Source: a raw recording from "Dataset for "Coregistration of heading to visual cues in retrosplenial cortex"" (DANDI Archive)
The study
The authors image calcium activity in retrosplenial cortex of awake, head-fixed mice inside a round, air-floated chamber with visual cues on its wall, to ask how this cortex aligns the sense of heading with visual landmarks. The collection covers different wall cues, ways of changing heading, and imaged cells or axons.

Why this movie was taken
It is one of many such recordings, not selected for its content. A motor turns wall and floor around male mouse SKKS080; the wall has one black cue on a noise pattern. Excitatory neurons express GCaMP6s (Emx1-Cre transgenic; brighter when calcium rises), imaged by two-photon microscopy. Left: fluorescence, fixed contrast. Right: dF/F against each pixel's 25th percentile in the clip, -15.7% (black) to +103.6% (white). Pixels 2.18 µm. This excerpt (first rotation block) has 150 frames, each averaging 4 raw frames, 0-59.6 s at the paper's 10 raw frames/s; the file states about 20, so timing is uncertain. Heading starts at 211°; full turns end at 14.8, 30.4 and 45.8 s. Cue position and lighting times are not given. Sideways motion was corrected; focus shifts remain and can change the whole field. Bleaching was not corrected.

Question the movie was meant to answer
Does activity of individual neurons vary with heading relative to the chamber, and is any such pattern repeated across turns?

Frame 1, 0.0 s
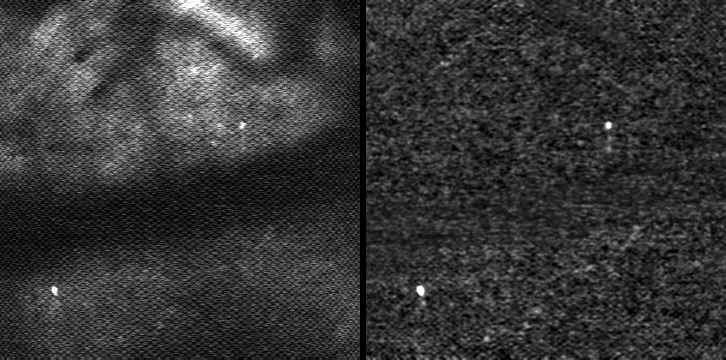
This is retrosplenial cortex, where excitatory neurons combine visual landmarks with self-motion and head-direction input reaching them partly from the anterior thalamus. In other work, some of these cells fire only over a limited range of headings. GCaMP6s reports that firing indirectly: spikes let calcium into the cell, the sensor brightens, and the signal then takes a second or more to fade. Here the motor turns the wall and floor around a head-fixed mouse, so the vestibular organs should report little rotation and the landmark view is probably the main heading signal. A heading-tuned neuron should light up once per turn, at the same heading.

At the start, heading 211°, the population is mostly quiet. Two compact sources, probably somata, stand far above their own baselines, one on each side of a dark band that is probably a large surface vessel, perhaps the midline sinus, shadowing the tissue. Their confinement to single spots argues against a focus shift, which would change the whole field. The faint trail below each runs the same way, so it may be residual motion rather than a dendrite. Because GCaMP6s is slow, both may have fired before the clip began. One moment cannot separate heading tuning from spontaneous firing; later turns can.

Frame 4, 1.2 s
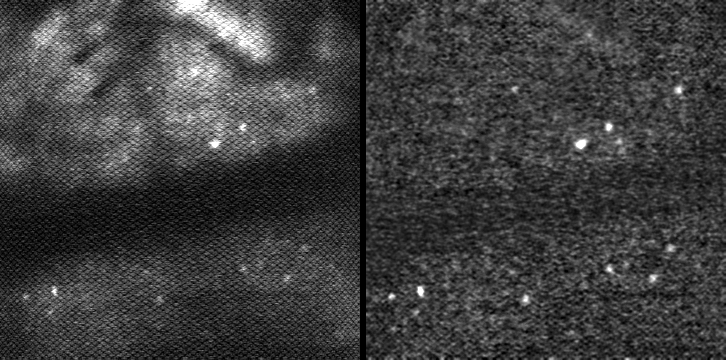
Several excitatory neurons have just fired almost together. For the first 0.8 s only the two original cells stood out clearly, joined late by a faint neighbour of the one beyond the dark band. Within the next frame, about eight more compact sources rose on both sides of the band, the strongest close to the original cell on the near side. That original cell had faded and now brightens again, so it probably fired a second burst. Its partner across the band stayed bright throughout, which suggests continued firing.

Such joint onset suggests a shared drive, perhaps a landmark entering view, the start of movement or a change in arousal. The surrounding tissue brightens in the same frame, by about 17% on the near side and 11% across the band, while the dark band itself barely changes. That could be shared activity in the neuropil, or the tissue moving in focus, so part of the joint onset may not be spiking. The heading has moved only about 30°. Reappearance of the same group at this heading next turn would favour tuning.

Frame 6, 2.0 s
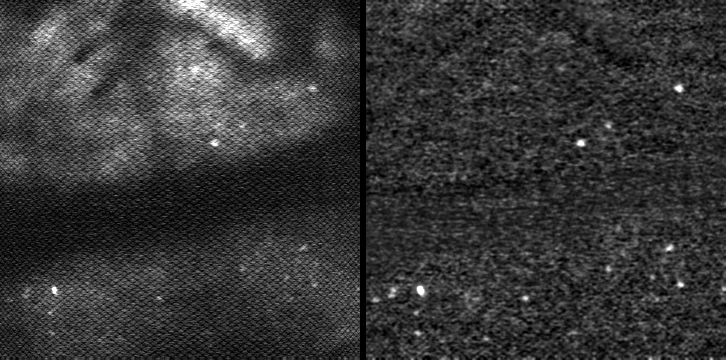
The shared burst is breaking up, and individual neurons are following different courses. On the near side of the dark band, the brightest cell stays strongly active though slightly weaker, while its close neighbour fades steadily, as expected if it stopped firing and is clearing calcium. Farther along that side, another member of the burst strengthens by 1.6 s and holds, so it probably kept firing after the others. Across the band, the long-bright cell persists and a new compact source appears by 2.0 s, while several members of the earlier group dim.

Some of those dimmed within one frame, and two partly returned in the next. Calcium clearance would not reverse like that, and the near-side tissue falls from about 17% above its quiet level to about 4% over the same two frames, so a small focus shift may have contributed to both the apparent joint onset and the dimming. The staggered courses still point to cell-specific firing. Heading has advanced only about 20°, too little to show tuning.

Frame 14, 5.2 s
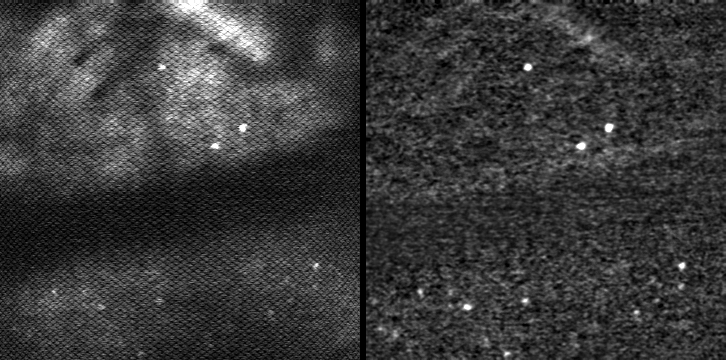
The first burst dies away and a second, partly different group of neurons fires. On the near side, the neuron farther along drops sharply by 2.4 s, whereas the bright cell beside the band declines slowly, still strong at 3.2 s and weak by 4.0 s. Between 4.0 and 4.8 s that cell and its close neighbour flare again, joined by a previously quiet neuron farther from the band, and all three stay bright at 5.2 s. Across the band, another cell had already risen by 4.0 s, while the long-bright one fades gradually, as expected when firing stops and calcium is cleared.

Because the second rise was staggered across the band and held, renewed spiking explains it better than focus, though brief brightening along the bright elongated structure at 3.6 and 5.2 s shows the tissue still moves.

The two bursts lie roughly 80° apart within one turn. For the pair that fired twice, that weakens a single narrow heading field; broad tuning, repeated wall features or arousal remain possible.

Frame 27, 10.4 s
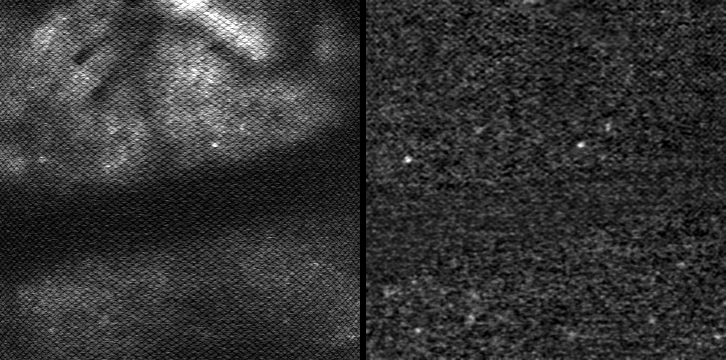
The second burst winds down at a different pace in each neuron, leaving only a few active by 9.6 s. The neuron farthest from the band fades steadily and is almost at baseline by 7.2 s, as expected when spiking stops and calcium is cleared, then fires again weakly near 9.0 s. Of the close pair, the cell farther from the band stays strong until 8.0 s. Its partner beside the band never falls silent: it weakens at 8.4 s but stays well above baseline and strengthens again by 10.4 s, so it has probably kept firing through much of the turn.

Elsewhere on the near side, a new neuron is bright at 7.6 and 8.0 s and about half as strong a second later. That pace fits clearance in transgenic GCaMP6s mice, where half-decay is about 0.4-0.65 s (PMC4177405), although the tissue also moves then. By 10.0 s another near-side neuron, far from the pair, lights and holds.

This spans about 130° of heading. The sparse spell could reflect sparsely represented headings or lower arousal; the next turn should help distinguish these. The band-side cell, active from about 30° to 250° into the turn with only a short pause, is no narrow heading cell.

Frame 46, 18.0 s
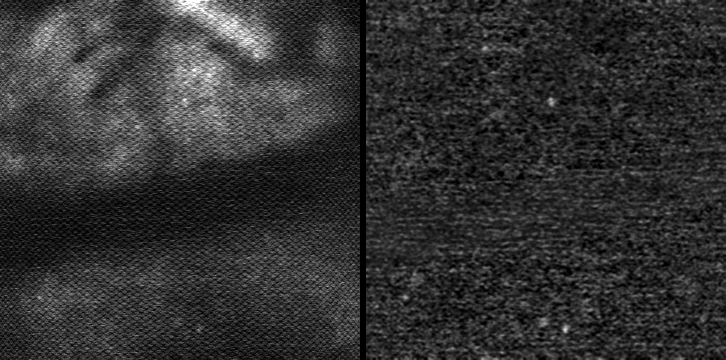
The population passes into its second turn with small, staggered firing and no repeat of the opening joint burst. The neuron beside the band, active through most of the first turn, peaks at 10.8 to 11.2 s and is gone by 11.6 s, faster than calcium clears, so tissue movement probably sharpened its loss. It stays silent afterwards, which suggests that its firing really stopped.

On the dimmer side of the band, one neuron is faint at 12.8 s, strong from 14.4 to 15.2 s and gone by 18.0 s, a course that fits spikes followed by calcium clearance. A companion deeper in that side climbs from 11.6 to 14.4 s but is lost by 15.6 s. Band margins and vessel edges brighten at 14.4 s, so motion may exaggerate both rises.

After 14.8 s, another cell on the dimmer side stays active from 15.6 to 18.0 s, and one on the brighter side lights by 16.8 s and persists, so each probably kept spiking.

At 16.0 s the chamber revisits the heading of the first burst. The absence of its brightest members weakens group tuning to that view and favours a transient drive, such as arousal or movement onset. One repeat is too few to judge individual tuning, because responses can fail on single passes.

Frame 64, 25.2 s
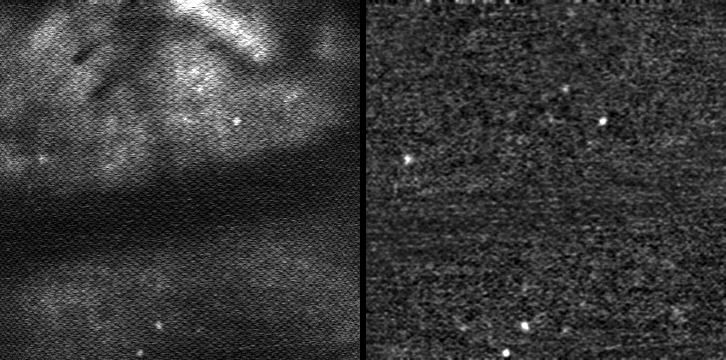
Firing passes between neighbouring neurons on the dimmer side of the dark band. The cell already bright at 18.0 s, probably the one active since 15.6 s, is joined at 19.2 s by several close neighbours. One of these outlasts most of the others but is lost by 22.8 s, and the long-active cell is faint by 24.0 s. Another member, weak at 21.6 s, then strengthens to 24.0 s and stays bright, while a new cell nearby lights at 25.2 s. Such staggered courses fit cell-specific spiking better than focus drift. Different heading preferences could produce this order, but so could chance.

Across the band, one neuron brightens at 20.4 s, falls nearly to baseline by 22.8 s, then fires more strongly from 24.0 s. Another lights at 25.2 s, at the same place as the one that appeared at 10.0 s. The two onsets lie within about 20° of the same heading, so this cell is the first candidate for a response that repeats from turn to turn.

About 20 s revisits the second burst's heading without a comparable near-side burst, and the neuron beside the band that dominated the first turn stays silent. About 25 s revisits the first turn's sparse spell, yet several cells are active. That makes changing arousal or spontaneous firing a better account of the population's ups and downs than heading.

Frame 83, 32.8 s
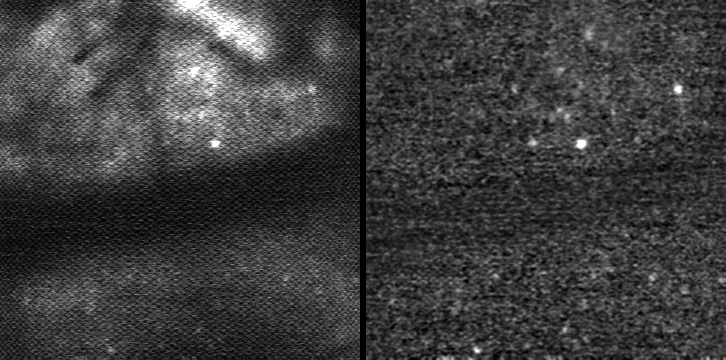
The active neurons turn over as the second rotation ends, and as the third begins two prominent members of the opening burst fire again. On the brighter side of the dark band, one neuron active at 25.2 s is lost at 26.0 s, quick for GCaMP6s, and the tissue shifts sideways then; the neuron that had also fired in the first turn stays bright to 26.8 s and is faint by 27.6 s. On the dimmer side, one cell fades unevenly until about 30.4 s, as expected when calcium is cleared after spiking.

From 30.0 s a brighter-side neuron far along the tissue is active, weakens, then brightens again at 32.4 s. The neuron beside the band, silent throughout the second turn, jumps from weak at 31.6 s to strong at 32.0 s, probably with a fresh burst of spikes. By 32.8 s the near-side tissue is about 16% brighter, so focus or shared neuropil activity may add to the weaker signals.

Both cells were also bright at 1.2 to 2.0 s, and 32.0 to 32.8 s covers nearly the same headings. This is a partial return of the first burst after one turn without it. A heading preference that fails on some turns could produce this, but so could a slow change in excitability or arousal. The band-side cell fired through most headings in the first turn, which favours the latter for that cell.

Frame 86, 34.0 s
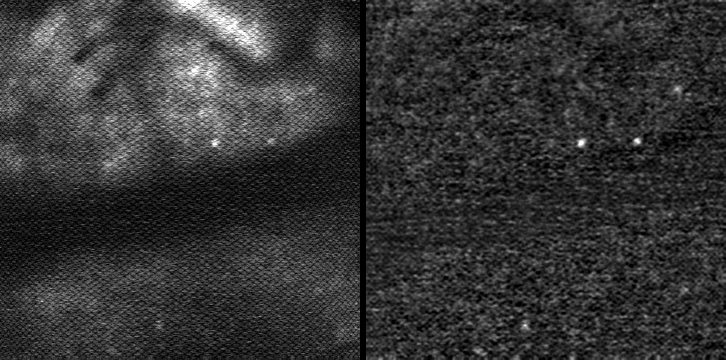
A second neuron beside the dark band fires on its brighter side just after the strong cell, so activity there is staggered rather than shared. The newcomer is barely above background at 32.8 s, bright by 33.2 s and still bright at 33.6 s. Such an abrupt, held rise fits a burst of spikes loading the cell with calcium, while its neighbour has already passed its peak and declines. Across the band, one neuron is lost by 33.6 s as a different one appears, though that cell is already faint at 34.0 s.

At 34.0 s both band-side cells dim, and the neuron farther along the tissue drops to faint within one frame. The background darkens too, so a focus shift probably adds to these falls.

Heading has advanced only about 28°. The newcomer's onset corresponds to roughly 2.5 and 17.6 s in earlier turns, and no source stood at its place on either pass, so this is not yet a repeated response. Its neighbour was active at this heading in the first turn but silent in the second.

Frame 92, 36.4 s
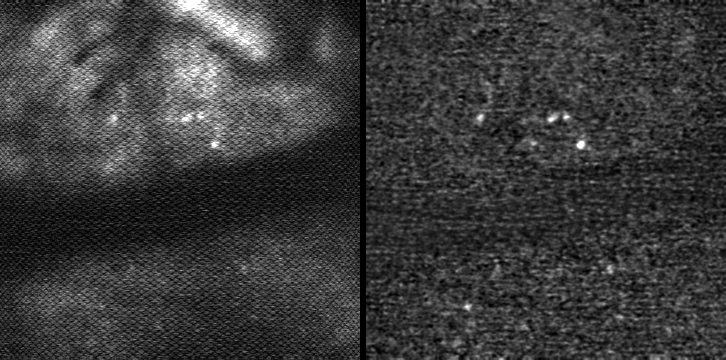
The neuron beside the dark band fires another burst, and a small group joins it. Both band-side cells fade from 34.0 s, as expected when spiking stops and calcium is cleared; by 35.2 s one is nearly lost and the other, the brighter of the two, is faint. That neuron then flares at 35.6 s, together with a close pair farther from the band, and all three hold to 36.4 s, when another neuron farther along the same side lights. Across the band, one cell peaks at 34.8 to 35.2 s and fades as a different one appears. These opposite, cell-specific courses favour renewed spiking over a focus shift.

The 35.6 s onset matches about 5.0 and 20.1 s, so this small burst falls near the heading of the first turn's second burst. The band-side neuron took part in both. The close pair did not: it lies apart from the first-turn partner, which shows only a faint rise now. In the second turn the band-side neuron was silent at this heading. It has now fired over about 80° of this turn, as it did over much of the first, which fits a long active spell better than a narrow heading field.

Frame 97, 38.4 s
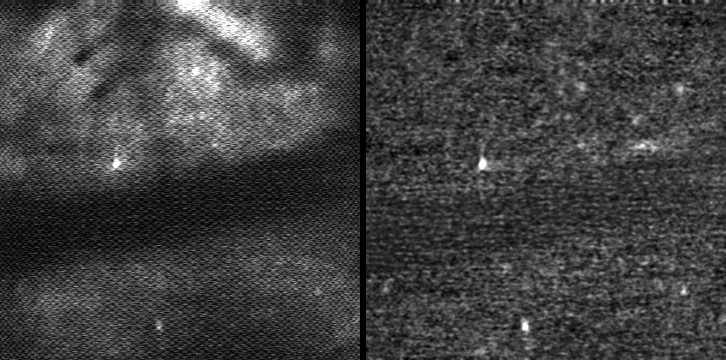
The small burst gives way to other neurons on both sides of the dark band. On the brighter side, the close pair fades from 36.8 s, and the band-side cell follows, bright until 36.8 s and weak by 37.6 s, as expected when spiking stops and calcium is cleared. The neuron farther along is nearly lost within one frame, so motion probably contributes. Meanwhile, the second band-side neuron, last active at 33.2 to 34.4 s, fires again at 36.8 s and holds to 38.0 s; its smear along the band edge at 38.4 s suggests movement. Another near the band climbs from a haze at 37.2 s to the strongest signal at 38.4 s, probably as successive spikes add calcium.

Across the band, the cell that flickered at 33.6 s, and that was active late in the second turn, appears abruptly at 36.8 s and stays bright, suggesting continued firing. Tissue on both sides brightens by 10 to 16% over these frames, which could be shared neuropil activity or focus.

Heading advances about 47°. The climbing cell's peak matches roughly 7.5 and 23.2 s, when nothing was active at its place; the neuron seen at 8.0 s lies some 70 µm away. So it does not repeat an earlier response.

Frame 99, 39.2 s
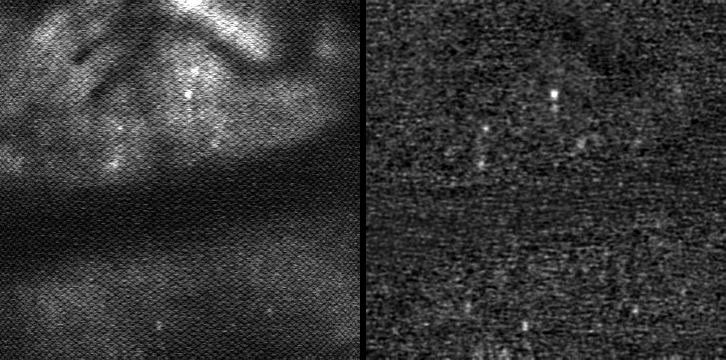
Firing shifts to another neuron on the brighter side of the dark band as the climbing cell winds down. The newcomer, farther from the band, is indistinct at 38.4 s, strong by 38.8 s and still strong at 39.2 s, which fits a fresh burst of spikes loading it with calcium. The climbing cell drops over the same frames and is faint at 39.2 s, when a small source appears just beyond it. Opposite courses in nearby neurons argue for cell-specific spiking, although the tissue also darkens at 39.2 s, so a focus change probably speeds the fall.

Across the band, the abruptly active cell persists but weakens, while another is lost by 39.2 s as a faint different source appears.

Heading advances only about 19°. The newcomer's onset matches roughly 7.8 and 23.6 s, but nothing was active at its place then, so it shows no repeat. The neuron seen at 8.0 s is a different cell, much farther along the tissue. The small source at 39.2 s lies close to where that neuron was, but its brief, weak signal is too little to show tuning.

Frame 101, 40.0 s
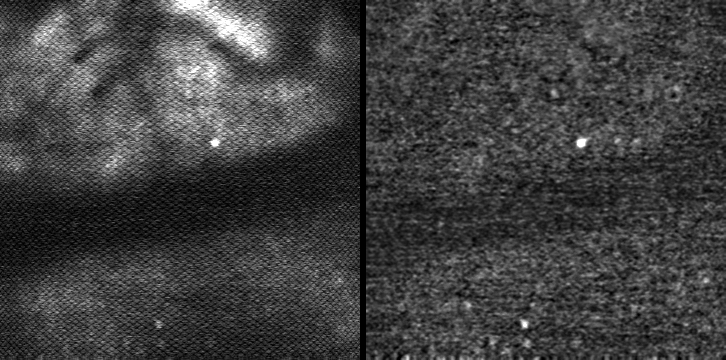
The neuron beside the dark band, on its brighter side, fires strongly once more as the newcomer farther from the band falls silent. The band-side cell is weak at 39.2 s, brighter with a short extension at 39.6 s, and by 40.0 s a compact source that dominates the field, probably because successive spikes load it with calcium. The extension, largely gone at 40.0 s, could be a process but may only be motion. The newcomer weakens over the same frames, and the climbing cell fades into haze. The tissue on both sides brightens sharply at 40.0 s, so simple dimming cannot explain those falls; it could reflect shared neuropil activity or focus.

Across the band, the abruptly active cell stays bright, suggesting continued firing, while a fainter neighbour is lost by 39.6 s.

The strong signal at 40.0 s matches roughly 9.0 and 24.8 s. This same neuron was active at the first of those, but silent at the second; the brighter-side neuron active from 24.0 s is a different cell. It has now fired at many headings in this turn, as in the first, so the agreement between those turns says little about heading tuning.

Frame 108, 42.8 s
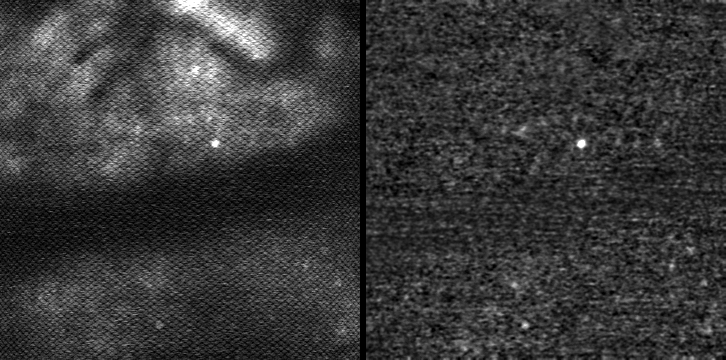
The neuron beside the dark band probably keeps spiking throughout, while many others brighten briefly around it. It dominates until 41.2 s, dips at 41.6 s just as about a dozen compact sources stand out on both sides of the band, then recovers by 42.0 s and stays strong at 42.8 s. The field also shifts slightly sideways at 41.6 s, so a brief movement probably took the band-side cell partly out of plane and brought others in. Not every source follows that pattern: some last only a frame or two, whereas one across the band fades over more than a second and a few remain visible at 42.8 s, as expected of real spiking. Tissue on both sides was already 15 to 20% brighter from about 40.0 s, so shared neuropil activity or arousal could be mixed in.

Heading advances about 65°. The 41.6 s event matches roughly 10.4 and 26.3 s, where no comparable burst occurred, so group tuning gains no support. The band-side cell was active at this heading in the first turn but silent in the second. The neuron that fired near this heading in both earlier turns, at 10 to 12 s and 25 to 27 s, stays silent now, so its response is not reliable either.

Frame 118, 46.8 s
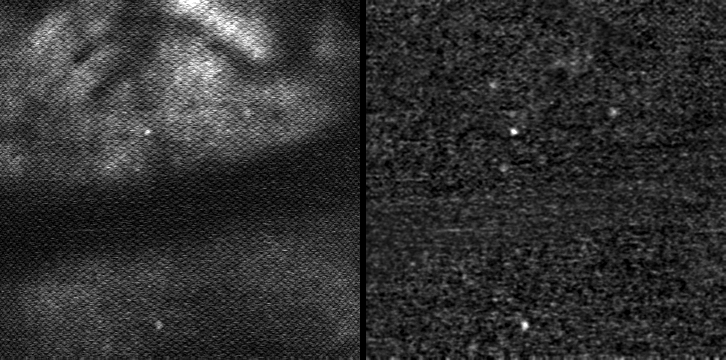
Activity passes from one neuron to the next on the brighter side of the dark band as the third turn ends. The long-active band-side cell is weaker at 43.6 s and faint at 44.0 s, just as a neuron slightly farther from the band brightens. That cell, the band-side cell's partner in the first turn, stays strong to 44.8 s, so it probably kept spiking. By 45.6 s it fades as its close neighbour joins in; the neighbour outlasts it, and a neuron farther along is strongest at 46.8 s. The band-side cell partly returns at 44.4 s, so a focus shift may sharpen the first handover, but the later staggered courses favour cell-specific firing.

Across the band, the cell visible at 42.8 s is nearly lost by 43.6 s, then bright from 45.2 s onward, which suggests renewed spiking.

Heading advances about 94°. The partner was silent at this stage of the first two turns. The cell across the band, bright again at 45.6 s, was silent at the matching 14.7 s and only fading at 30.3 s, so it follows long active spells rather than one heading. The close neighbour is more suggestive: it also lit at 30.4 to 32.4 s, near the start of the previous turn, but not clearly at the starts of the first two.

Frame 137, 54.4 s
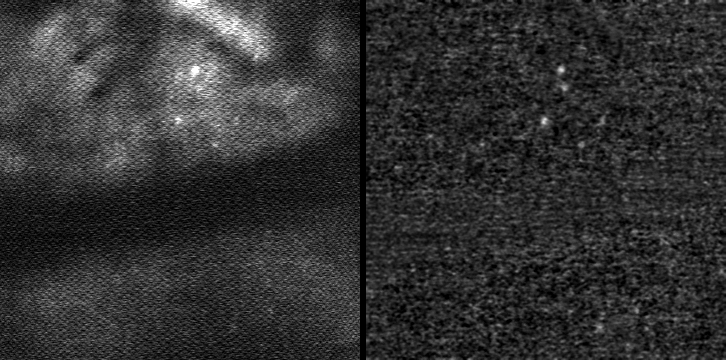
The fourth turn begins without the opening joint burst, and firing passes through a near lull to a small burst and then one strongly active neuron. On the brighter side of the dark band, the cell prominent at 46.8 s fades by 48.0 s while its immediate neighbour rises and stays visible to 49.6 s. Another cell farther along is active from 48.8 to 50.0 s, weakens, then fires again at 51.2 to 51.6 s before fading, as expected while calcium is cleared. Across the band, the long-active neuron is faint by 49.2 s, when a different one is briefly bright.

After the lull at 50.8 s, several brighter-side neurons light together at 51.2 s, with almost no change in the surrounding tissue, so shared spiking fits better than focus. One of them, farther from the band, stays strong to 54.0 s and is weaker at 54.4 s, when a close companion appears. Its staying in place suggests sustained firing and recovery rather than drift.

Heading advances roughly half a turn. The strong cell's onset matches about 5.4, 20.9 and 36.1 s, when nothing was active at its place, so it shows no repeat. The band-side neuron that dominated the third turn is silent for most of this interval and only weak near 53.4 s.

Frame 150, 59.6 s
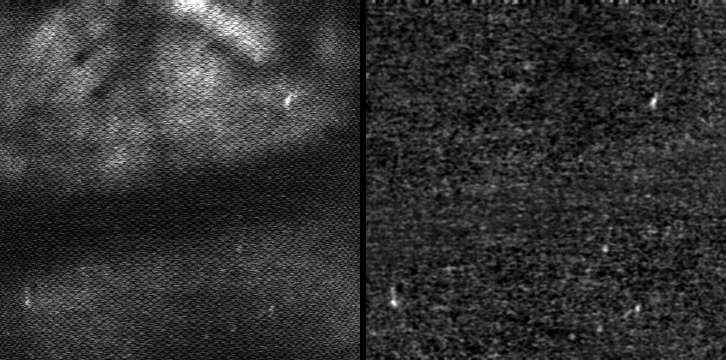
Firing moves from the brighter-side group to a single band-side neuron, and then mainly to cells across the dark band. The strong neuron fades from 54.4 s while its companion stays active and peaks at 55.6 to 56.0 s, so the two are not simply dimming together. By 56.8 s both are faint and a neuron at the band edge is strong, probably after a brief spike burst. It is lost by 58.0 s, when that side also darkens, so focus may speed its disappearance.

Across the band, one neuron is clearly active at 58.0 and 58.8 s and weaker at 59.6 s, consistent with calcium clearance. At 59.6 s two elongated sources appear, one on each side; their differently angled tails could be dendrites, but motion may contribute.

The band-edge cell is the second band-side neuron of the third turn, which first fired at a different heading (33.2 s) and was silent or weak at the headings matching now, so it does not repeat. The companion, in contrast, last fired at 25.2 to 26.4 s, within about 20° of its present heading, and a second brighter-side cell active from 54.4 to 56.4 s last fired at 40.4 to 42.0 s, also at a similar heading. The neuron of 10 and 25 s gives only a faint signal at 56.0 s. Each missed at least one turn, so these are candidates; averaging each neuron's response over more turns would test them better.

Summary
Retrosplenial excitatory neurons combine landmark views with self-motion and head-direction signals. GCaMP6s reports their spiking as a calcium rise that fades over a second or so. Here, few neurons were strongly active at once, and the active set kept changing. Two cells were bright at 0 s, about eight more rose together near 1.2 s, and a partly different group fired at 4.0-5.6 s. One neuron beside the dark band dominated the first turn, active from 1.2 to 11.2 s with a short pause, then was silent through the second turn (14.8-30.4 s), when firing was small and staggered. It returned strongly at 32.0 s and fired in repeated bursts to 43.6 s. Tissue on both sides was up to 20% brighter during parts of the third turn, and about a dozen sources stood out briefly at 41.6 s, when the tissue also moved. The fourth turn had a near lull, a small burst at 51.2 s led by one cell that stayed strong to 54.0 s, a short band-edge burst at 56.8 s, then mainly cells across the band. Two prominent members of the opening burst fired again early in the third turn, but not in the second or fourth.

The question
The movie answers this partly. Individual neurons clearly vary during rotation, but no reliable heading pattern repeats across turns. Cells can be followed by position, and across 69 active sources the activity in one turn did not resemble that at the same heading in the next more than at other headings. The most active neuron argues against simple tuning: beside the band, it fired at most headings in the first and third turns and hardly at all in the second and fourth, as a slow change in excitability, arousal or imaging depth would produce. A few cells are candidates. One fired at 10.0-12.0 and 25.2-27.2 s, about 225-290° past the starting heading in both turns, and faintly at 56.0 s, but missed the third turn. Two others fired near this heading in two of the four turns. With this many cells, a few such matches are expected by chance. Fewer than four turns, slow calcium and focus shifts limit the test.

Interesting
1. Many neurons brightened together near 1.2 s and 41.6 s. At 1.2 s the tissue brightened too, by about 17% on the near side, and at 41.6 s the tissue moved. This could be arousal or movement recruiting cells and neuropil, but focus is a strong rival (low confidence in shared firing). Another recording from this mouse also has brief joint brightening of cells and tissue, so it is not unique to this clip. Pupil and locomotion tracking plus a calcium-independent red marker would separate the causes.

2. The band-side neuron was active in alternate turns, over a wide range of headings each time. It may switch between active and silent states, or the imaging plane may have drifted off it (high confidence in the pattern, low in cause). Many more turns with depth tracking, stopping rotation at several headings, and comparing darkness with visible cues would test whether the view matters at all.

3. At 59.6 s, sources on opposite sides have differently angled tails, while other sources remain compact. Dendrites filled with calcium alongside their somata could look like this, but motion within the averaged frames could too (low confidence). A structural z-stack and faster, unaveraged imaging would show whether the tails follow real processes.

